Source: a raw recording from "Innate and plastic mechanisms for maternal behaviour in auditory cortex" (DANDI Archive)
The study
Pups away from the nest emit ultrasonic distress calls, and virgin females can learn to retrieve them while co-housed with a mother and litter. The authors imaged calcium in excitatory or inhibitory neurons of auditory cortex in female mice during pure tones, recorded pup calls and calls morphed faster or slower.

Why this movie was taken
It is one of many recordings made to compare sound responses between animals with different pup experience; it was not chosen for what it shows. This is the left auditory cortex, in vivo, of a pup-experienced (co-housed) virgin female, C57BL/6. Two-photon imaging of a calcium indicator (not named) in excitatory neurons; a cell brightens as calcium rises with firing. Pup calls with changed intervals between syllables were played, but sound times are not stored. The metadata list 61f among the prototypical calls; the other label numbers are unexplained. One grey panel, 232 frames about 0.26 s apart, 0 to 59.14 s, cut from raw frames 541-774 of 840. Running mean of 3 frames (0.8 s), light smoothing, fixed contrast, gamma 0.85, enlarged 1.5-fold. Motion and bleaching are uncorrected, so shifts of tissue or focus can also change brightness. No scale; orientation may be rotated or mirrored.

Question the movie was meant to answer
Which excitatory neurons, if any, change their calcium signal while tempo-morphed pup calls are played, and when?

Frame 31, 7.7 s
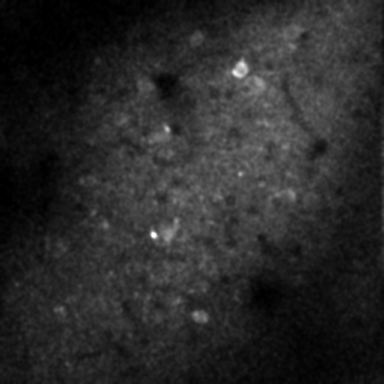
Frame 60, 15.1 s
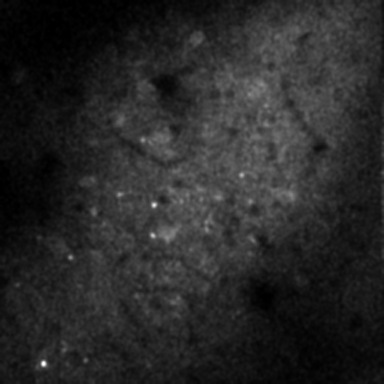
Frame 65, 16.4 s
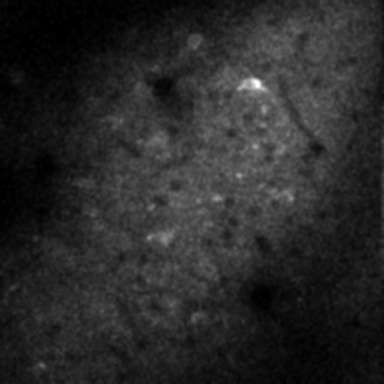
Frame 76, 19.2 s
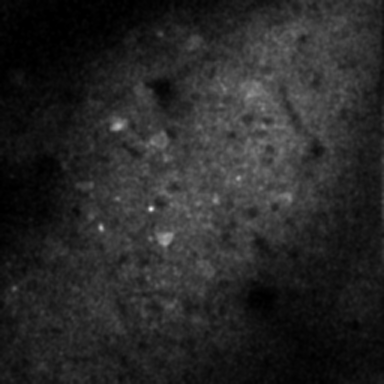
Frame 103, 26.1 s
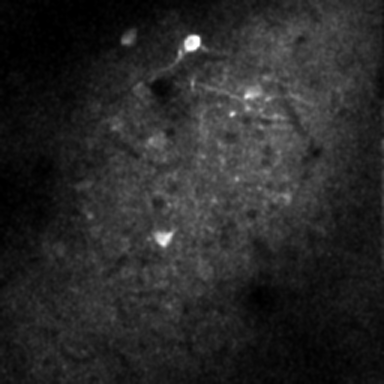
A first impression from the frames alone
Two distant, modestly bright cells fire together six times, about every 10.2 s. Seen: both leave background at about 5.9, 15.9, 26.4, 36.4, 46.9 and 57 s, with intervals close to 10.2 s, while the vessels stay in place at most onsets. The brightest cells do not share these onsets. Inference: a stimulus repeated at this interval is the best explanation, so the likely sound-responsive cells are among the least conspicuous ones. An internal rhythm is not excluded without sound times.

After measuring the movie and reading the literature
A few cells fire together every ten seconds
In the hearing cortex of one pup-experienced female mouse, four cells or cell-like spots brightened together six times, about every 10.2 seconds, and largely did so again in a second pup-call recording, most likely because a call was played each time, although the sound times needed to prove this are missing.

The decisive test could not be run: no sound times are stored and there is no silent recording. What follows establishes timing, not cause.

The first reader saw two cells in the auditory cortex of a pup-experienced female brighten together about every 10.2 s. That is right. After registration both rise at 6 of 6 onsets, each time by more than the largest rise at any other time, while two empty-tissue controls never do. Onsets are about 40 frames apart, and reliability peaks at that trial length.

The pair belongs to a slightly larger group. An upper cell and a dim spot also rise at 6 of 6 onsets; two upper-right spots do so less regularly and were dropped. The claim that responders are the least conspicuous cells needs narrowing. Of 97 active spots, the four rank 8th, 13th, 22nd and 78th by signal range; but 18 of the 20 largest do not follow the onsets, including the triangular cell and the top cell.

The strongest support is a second tempo-morph recording of the same field. At the same coordinates and the same 40-frame period, two cells rise at 6 of 6 onsets and the other two at 4 of 6. Under tones the same field shows no 40-frame group (0 of 91 spots), though the tone interval is unknown and depth may differ slightly. Three other mice show none, and two of them also heard tempo-changed calls; this counts against a general effect, or reflects other trial intervals or fields without responsive cells.

Image shifts lie near 5 of 6 onsets, yet shift speed does not track the rise (correlation -0.03), and tissue brightness stays flat. The three-frame averaging smears onsets by about a frame and cannot produce a 40-frame period; the excerpt only limits us to six cycles. One measurement is less clean: the correlation between the lower and upper cells is exceeded when one trace is shifted by 38 frames, roughly one period.

The best explanation, at about 85%, is a repeated pup-call trial that excites a few cells. A slow internal rhythm or a trial-locked movement is not excluded.

This would be ordinary biology. The nearest paper opened reports that about 5% of superficial auditory cortex cells in trained mice respond reliably to a learned sound; sparse sound responses are known in awake rats, and mothers recruit call-responsive cells. The source abstract concerns broadened excitatory responses to calls, but the paper was closed to us. What remains is local: four responders and a likely trial interval in one field of one mouse.

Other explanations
1) Internal slow rhythm or arousal cycle, about 6%: it would need the same 40-frame period in two recordings; absent under tones in the same field. Not excluded without sound times. 2) Trial-locked movement, startle or equipment cue, about 7%: shifts lie near 5 of 6 onsets in the main movie, but shift speed has no clear phase dependence and correlates -0.03 with the rise of B in both movies; behaviour was not recorded here. 3) Focus or lateral motion bringing cells into view, about 2%: one onset has a 0.2 px shift, and neighbouring structures and control patches do not change together. Axial motion was not measured directly. 4) Chance or processing, below 1%: 0 of 12 control rises in each movie exceed the null maximum. The 3-frame mean can move an onset by about a frame and lengthen it, but cannot create a 40-frame period; no frames are duplicated; the cut shows only six cycles; fixed contrast and gamma distort amplitudes, not timing.

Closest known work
Nearest opened: PMC7459331 (passages): two-photon imaging in mice, about 5% of layer 2/3 cells respond reliably to a learned sound; same sparse reliable responders, but trained artificial sounds and known sound times. PMC2214813 (passages): in awake rats a stimulus strongly drives under 5% of cells; electrical recording, no pup experience. PMC5830453 (passages): mothers recruit neurons highly responsive to pup ultrasonic calls; patch recording under anaesthesia. PMC8387235 (passages): pup-call responses grow in left auditory cortex of co-housed virgins; units and photometry. PMC13321355 (passages): brain-wide pup-call responses, not cellular imaging of this field. PMC7677212 (source): could not be opened; abstract via the record only. Left as new: only the 10.2 s timing in this field and which cells carry it, not a new phenomenon.

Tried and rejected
Rejected as causes: lateral motion, global brightness change, duplicate frames, chance. No absolute clock shared by the two recordings could be recovered. The tone protocol interval was not established: the highest tone-field value, 0.61 at 59 frames, rests on three cycles, and B, L, U and D show no period above 0.22; so absence of a 40-frame group under tones is weak evidence about tone responses. Patch similarity of the tone movie to the main movie is 0.80-0.97, lowest at B, so depth may differ slightly. E and F do not repeat well (2 and 3 of 6 in the second movie) and are dropped from the group. Amplitudes could not be assigned to call tempo. My first report said that quiet cells carry the response; the ranking in a check narrowed this.

